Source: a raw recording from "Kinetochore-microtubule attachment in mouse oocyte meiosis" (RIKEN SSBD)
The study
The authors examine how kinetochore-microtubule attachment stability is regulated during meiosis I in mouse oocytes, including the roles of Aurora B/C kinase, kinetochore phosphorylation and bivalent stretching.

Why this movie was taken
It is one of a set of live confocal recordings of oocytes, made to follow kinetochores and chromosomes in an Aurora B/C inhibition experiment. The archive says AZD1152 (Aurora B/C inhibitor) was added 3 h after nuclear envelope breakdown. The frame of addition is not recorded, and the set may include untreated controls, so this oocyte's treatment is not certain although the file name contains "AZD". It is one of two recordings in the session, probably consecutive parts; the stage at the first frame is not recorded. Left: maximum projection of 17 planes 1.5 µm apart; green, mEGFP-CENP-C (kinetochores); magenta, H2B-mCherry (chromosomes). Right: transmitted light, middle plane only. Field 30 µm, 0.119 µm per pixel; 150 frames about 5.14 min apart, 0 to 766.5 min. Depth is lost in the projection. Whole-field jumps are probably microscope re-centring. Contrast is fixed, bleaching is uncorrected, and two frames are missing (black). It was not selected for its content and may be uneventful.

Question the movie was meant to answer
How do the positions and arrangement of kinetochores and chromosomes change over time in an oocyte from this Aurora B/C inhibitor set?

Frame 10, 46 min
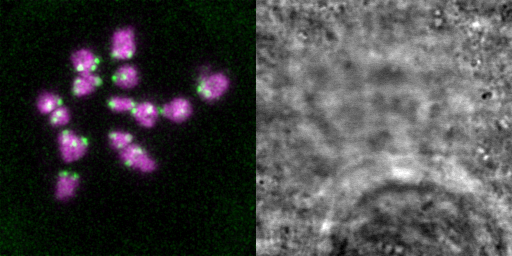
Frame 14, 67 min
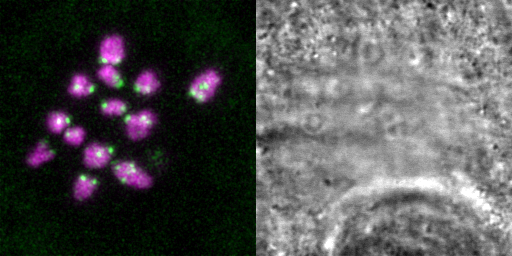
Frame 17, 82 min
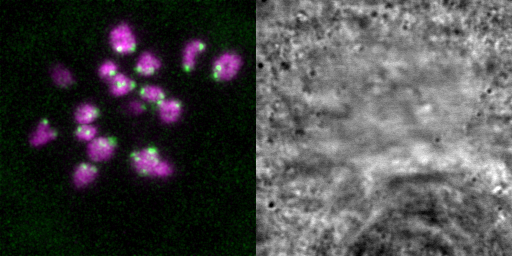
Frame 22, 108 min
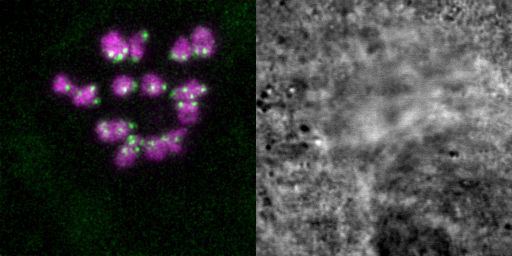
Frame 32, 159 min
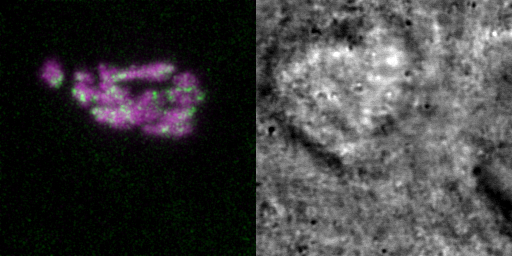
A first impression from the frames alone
Meiosis I chromatin stretches out abruptly with no visible plate and some bivalents not yet gathered. Seen: at 129 min the bivalents are still mostly separate and compact. At 149 min several remain apart from a one-sided cluster. By 159 min, two frame intervals later, the chromatin is a drawn-out group with long strands and one body still outside. Known: Aurora B/C activity supports error correction and spindle checkpoint signalling, so its loss can permit anaphase with poor alignment. Inference: the oocyte may have entered anaphase I without finishing congression. A very brief plate, or one seen obliquely, is not excluded at 5 min sampling.

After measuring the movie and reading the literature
Egg cell's chromosomes stretch suddenly, then recoil
In one mouse egg cell from an Aurora-inhibitor experiment, scattered chromosome pairs drew together and were stretched out within about 10 minutes, then sprang back into one ball, probably a failed first division of a known kind, but a flat movie cannot show whether they had lined up first.

In a normal first meiotic division, twenty bivalents line up on the spindle before homologues part and one set leaves in a polar body. The tests that would show whether this oocyte skipped the lining-up (depth, spindle and securin signals, an untreated control) cannot be run here, and the test that could be run went against the stronger claim.

In 1 of 1 oocyte (L15), bivalents are scattered at 129 min, cluster to one side by 149 min, and are drawn out in about 10 min: aspect ratio 1.1 at frame 30 and 2.9 at frame 34. By frame 39 they have recoiled to a round ball. The description of the shapes is right. 'Not gathered' is weaker: by frame 30 the outlying bodies are only 0.6-1.7 µm from the main mass, and at frame 31 one is 0.3 µm away. That is like the sibling L17 just before its anaphase, in size and in gaps.

L17 shows anaphase more plainly: bivalents stretch, homologues part at frames 42-43, the cortex bulges, and the chromatin recoils. Its one far outlier had joined beforehand. So stretch and recoil occur in 2 of 2 oocytes followed through, but ungathered bivalents at onset are clear in neither. L16 and L8 end too early.

A failed polar body in L15 is probable, not shown. An outlined body appears in transmitted light at frames 31-34, but the view also changes then. Chromatin bodies become smaller (half-maximum area 4.2-4.8 to 2.7-3.0 µm2), yet grow back to 4.1 µm2 late, unlike L17, and segmentation never finds forty. The profile test for two masses is not specific. The first version's 'half the area' and '0 of 114' statements were too strong and are corrected.

The maximum projection could itself hide a plate: one viewed face-on would appear as a disc of about this size, and bivalents stretched in depth would look round. The lopsided cluster and in-plane stretch argue against this, not decisively. Frame excerpting did not cause it, as all frames were checked, but a 5-min interval could miss a brief plate.

PMC3937256, the nearest paper opened, already reports polar body retraction and misaligned chromosomes when Aurora B and C are blocked, likens it to AZD1152, and cites checkpoint bypass. Cause in this oocyte is untested: treatment is uncertain and there is no control. What remains as new is only a detailed record of one oocyte.

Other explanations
(1) Bivalents had gathered on a brief plate seen face-on or obliquely: about 45% as the reason no plate is seen (it overlaps with anaphase). For: frame 30 is 15.1 x 13.6 µm, like the 14-15 µm span of the L17 group; kinetochore spots in L15 are 2.1 µm apart (frames 20-30), nearer L17 before anaphase (2.6) than is L16 (1.7), and lie near body centres (offset 0.45 radii, L17 0.32, L16 0.79). Against: lopsided cluster, gaps to 4.9 µm at frame 28, and the stretch runs in the image plane. My earlier size argument compared long and short axes and is withdrawn. (2) Spindle or chromatin deformation without homologue separation: about 20%. For: no clean split, late area recovery. Against: L17, temporary area fall, outlined body. (3) Nuclear envelope breakdown: under 5%; true breakdown in L16 looks different. (4) Pure re-centring or focus artefact: under 5% for the chromatin shape, as area stays 101-112 µm2 in frames 31-35 and change is continuous, although H2B signal rises about 20% from frame 30 to 34. A z shift could add to the suddenness and to the outlined body.

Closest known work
Nearest, PMC3937256 (opened). Same: with both Aurora B and C blocked by a dominant-negative kinase, oocytes start to extrude polar bodies and retract them, with misaligned chromosomes; it likens this to ZM447439 and AZD1152, and says 10 µM ZM447439 bypasses the checkpoint. Differs: different perturbation, describes univalents, and the passages read give no 5-min kinetochore record of onset. PMC4534787 (opened; review): misalignment, premature segregation, failed cytokinesis, partly with AZD1152. PMC3816256 (opened): AZD1152 in Sgol2-mutant oocytes raises K-fibre density and reduces stretching; different question. PMC3898714 (abstract opening only): meiosis I is unaffected by rare misaligned bivalents, so this need not be a drug effect. PMC2995614: not openable. Left as new: only the frame-level record of one oocyte.

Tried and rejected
Fixed-threshold body area ('about half') as proof of homologue separation: withdrawn; it also recovers from 4.4 to 7.2 µm2 late in the movie, and the first report quoted only the low window. Two-mass axis profile: not specific; second-peak prominence 0.13-0.30 also occurs in L17 before anaphase (frames 34, 41), against 0.14-0.27 in L15 frames 33-34 and 0.28-0.33 in L17 frames 45-47. Kinetochore spot counts (45-90, noisy). Integrated H2B as ploidy: bleaching, rising late signal, edge loss. Kinetochore offset and spacing to find spindle axis: does not separate end-on from side-on. Outlined body as a nucleus: rejected.

